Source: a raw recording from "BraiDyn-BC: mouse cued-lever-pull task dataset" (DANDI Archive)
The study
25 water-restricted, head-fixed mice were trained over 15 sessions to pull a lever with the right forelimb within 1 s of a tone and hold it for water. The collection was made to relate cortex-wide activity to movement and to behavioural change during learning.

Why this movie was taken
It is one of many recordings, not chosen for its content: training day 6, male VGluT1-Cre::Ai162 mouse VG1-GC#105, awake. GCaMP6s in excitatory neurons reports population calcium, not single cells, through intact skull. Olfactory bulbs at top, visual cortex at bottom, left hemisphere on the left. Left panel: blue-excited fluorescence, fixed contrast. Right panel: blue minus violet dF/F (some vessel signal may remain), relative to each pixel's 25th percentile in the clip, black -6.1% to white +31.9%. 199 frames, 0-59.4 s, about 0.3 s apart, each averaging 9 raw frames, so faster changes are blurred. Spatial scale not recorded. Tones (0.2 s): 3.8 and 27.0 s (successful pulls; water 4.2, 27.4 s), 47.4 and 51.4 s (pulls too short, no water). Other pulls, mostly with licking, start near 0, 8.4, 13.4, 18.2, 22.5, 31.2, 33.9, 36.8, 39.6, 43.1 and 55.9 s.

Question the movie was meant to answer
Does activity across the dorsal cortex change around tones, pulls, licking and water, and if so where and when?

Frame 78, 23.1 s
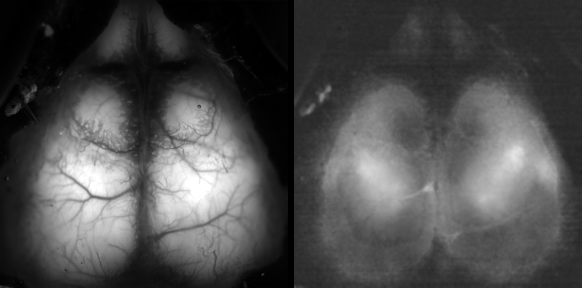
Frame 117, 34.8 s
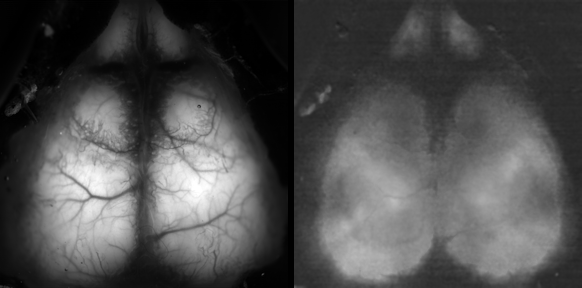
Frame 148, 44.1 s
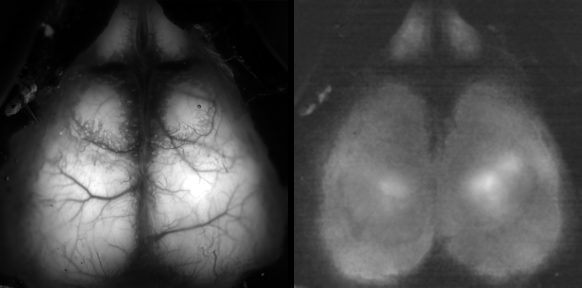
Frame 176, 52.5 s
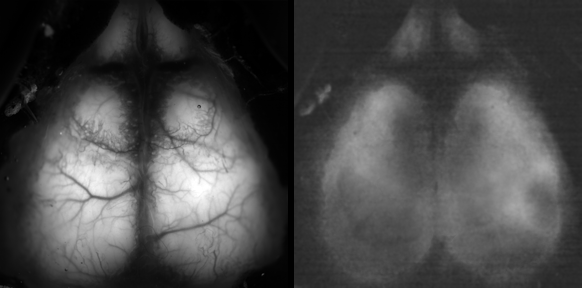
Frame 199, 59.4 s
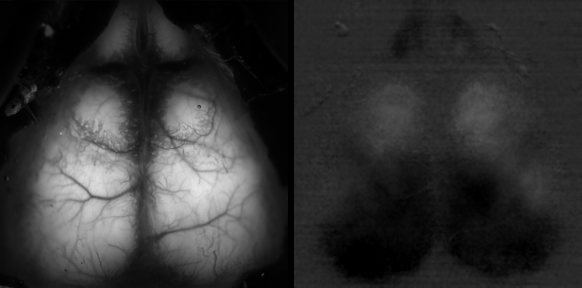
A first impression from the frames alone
Frontal cortex switches on a second or more before pulls while limb and visual cortex stay low. Frontal cortex is strongly raised at 47.4 and 55.8 s while limb or posterior cortex is low, with similar maps at 3.3, 27.0 and 59.4 s. Frontal activity starts by 45.6 and 54.9 s, with no lick contact recorded then. Afferent feedback from the coming pull cannot cause the early part. Preparation, an internal state, or unrecorded face or paw movement remain possible. Limb cortex is low at the same time, so a uniform rise in arousal does not explain it. The state is missing before some pulls (8.4 s), so it is not obligatory.

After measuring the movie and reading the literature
Frontal rise between pulls: preparation not shown
In one mouse's one-minute clip, front-of-brain activity rose while limb and visual areas stayed quiet before 4 of 14 lever pulls, but the rise is explained as well by time since the previous movement as by the coming pull, and facial movement was not measured.

What could not be tested comes first: no face or paw video, no whole-session alignment and no silencing were available, so the cause of this activity is open.

The first reader saw something real. In one minute from one mouse, frontal cortex of both hemispheres becomes active while hindlimb and visual cortex stay near or below their clip baseline. Before the 47.6 s pull, frontal signal climbs from 45.6 s to 16-18%; at 54.9 s it jumps 14% in one frame. It is visible in plain blue fluorescence without image shift. A frontal rise precedes 10 of 14 pulls, but the clear map with both other areas low precedes only 4 of 14, and across pulls with pauses of at least 2.4 s frontal exceeds hindlimb in 8 of 11 (p 0.10).

'Before pulls' is the doubtful part. The mouse pulls every 3-5 s, so any state late in a pause precedes a pull. Rises start 2.07 s after the previous bout (spread 0.27 s) and 1.33 s before the next pull (spread 0.45 s). Time since the last bout explains 57-59% of the signal in quiet frames; time to the next pull adds nothing, although the test finds a simulated fixed-lead 4% step in 80% of runs. This favours recovery after movement, but not firmly: the timing lock fails at a stricter threshold, signal decay limits how early a rise can appear, there are 13 pauses, and in one other mouse the rises sit closer to the next pull. A mouse timing each pull from the last would look alike.

Other ordinary contributors are likely. Hindlimb signal follows the body sensor (rho 0.93), so its low level fits stillness; face cortex rises with frontal cortex (rho 0.71), as does forelimb cortex (0.58). Three of the four clear cases precede tone-cued pulls, and tones come only after 3-4 s without a pull, so waiting for the tone is possible.

The strong repeated form was absent in all 4 other movies scored; a fifth was only plotted. Isolated early rises occurred before 7 of 47 pulls there, against 9 of 14 here.

The source paper plots pull-aligned activity in Fig. 7 and notes early nose and paw movement; I found no description of this state. The nearest paper opened, PMC9671502, reports pre-pull cortical changes and warns that recent pulls shape them; PMC10120783 reports raised anterior M2 after spontaneous stopping. What remains new is a small descriptive case: this frontal map in 4 of 14 pauses of one clip.

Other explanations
1. Preparation or pacing of the next pull, about 20%. For: body still, lead 0.5-2.0 s, frontal map, other5 timing; all frontal-only frames with a later pull in the clip had it within 2 s (base 63%). Against: no added effect of time to next pull in the main movie; absent before short-pause pulls; rare elsewhere. The 2 s statistic is not independent because such frames occur late in pauses.

2. Face, whisker or left-paw movement, about 50% as a contributor. For: frontal-face cortex rho 0.71, step-like onsets, lateral patches; the source says nose and forepaws move before the lever in its example session. Against: no movement record here.

3. Waiting for the tone, about 25% as a contributor. For: 3 of the 4 clear cases (4.0, 27.1, 47.6 s) precede tone-cued pulls, with the rise before the tone; tones need 3-4 s without a pull. Against: 55.9 s was uncued, as was the smaller rise at 42-43 s; long pauses select for tones.

4. Blood flow, motion or display, about 4% for the frontal rise (present in blue, no shift). For the limb trough about 30%: residual blood flow or the percentile baseline may deepen it.

5. Uniform arousal, under 5%: areas diverge.

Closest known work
Nearest: PMC9671502 (opened in parts), self-initiated water-rewarded lever pulls under wide-field imaging. Same: activity changes and can be decoded seconds before pulls; the authors say oscillations are likely enforced by repetitive recent pulls and that previous behaviour must be taken into account. Differs: motor-cortex inhibition from about 5 s before, limb cortex most informative. Left as new: a frontal-up, hindlimb- and visual-low map in 4 of 14 pauses of one clip, not found in the passages read.

PMC10120783 (opened in parts). Same: after spontaneous locomotion stops, anterior M2 activation increases within 3 s; activation falls slightly before starting. Differs: locomotion, group averages relative to rest, Thy1-GCaMP6f.

PMC8285666 (opened in parts). Same: frontal activity while a response is withheld; delay activity largely tied to anticipatory movement except focal ALM. Differs: whisker-cued delayed licking; suppression is orofacial and transient.

PMC8186564 (opened in parts): MOs recruited without movement, modulated by temporal expectation; differs by visual evidence task.

PMC12871110 (opened in parts): cortical motifs in the second before spontaneous forepaw movement; differs by Shank3 comparison.

PMC13746218 (abstract only): phase of a rotational mode predicts a cued lever pull; dataset not named in the abstract.

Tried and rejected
Motion (<=0.05 px) and clipping: rejected. Subtraction as source of the frontal rise: rejected, it is in the blue panel. Processing of the raw data: averaging 9 frames blurs onsets to 0.3 s and GCaMP6s is slow, so order within about 0.3 s is unreliable, but neither makes a 1-2 s divergence between areas; the percentile baseline can make limb cortex look 'suppressed'; the 60 s excerpt could over-represent the state. Fixed-window frontal vs HL: 8 of 11, p 0.10. Linear and step terms for time to next pull: no gain in the main movie. Lead-pause correlation: dropped as evidence because the two quantities share a term. Onset lock to the previous bout: fails at the 6% threshold and in other5. Day 10 movie: not scored by the frontal-only criterion. ROIs placed by eye, no atlas.

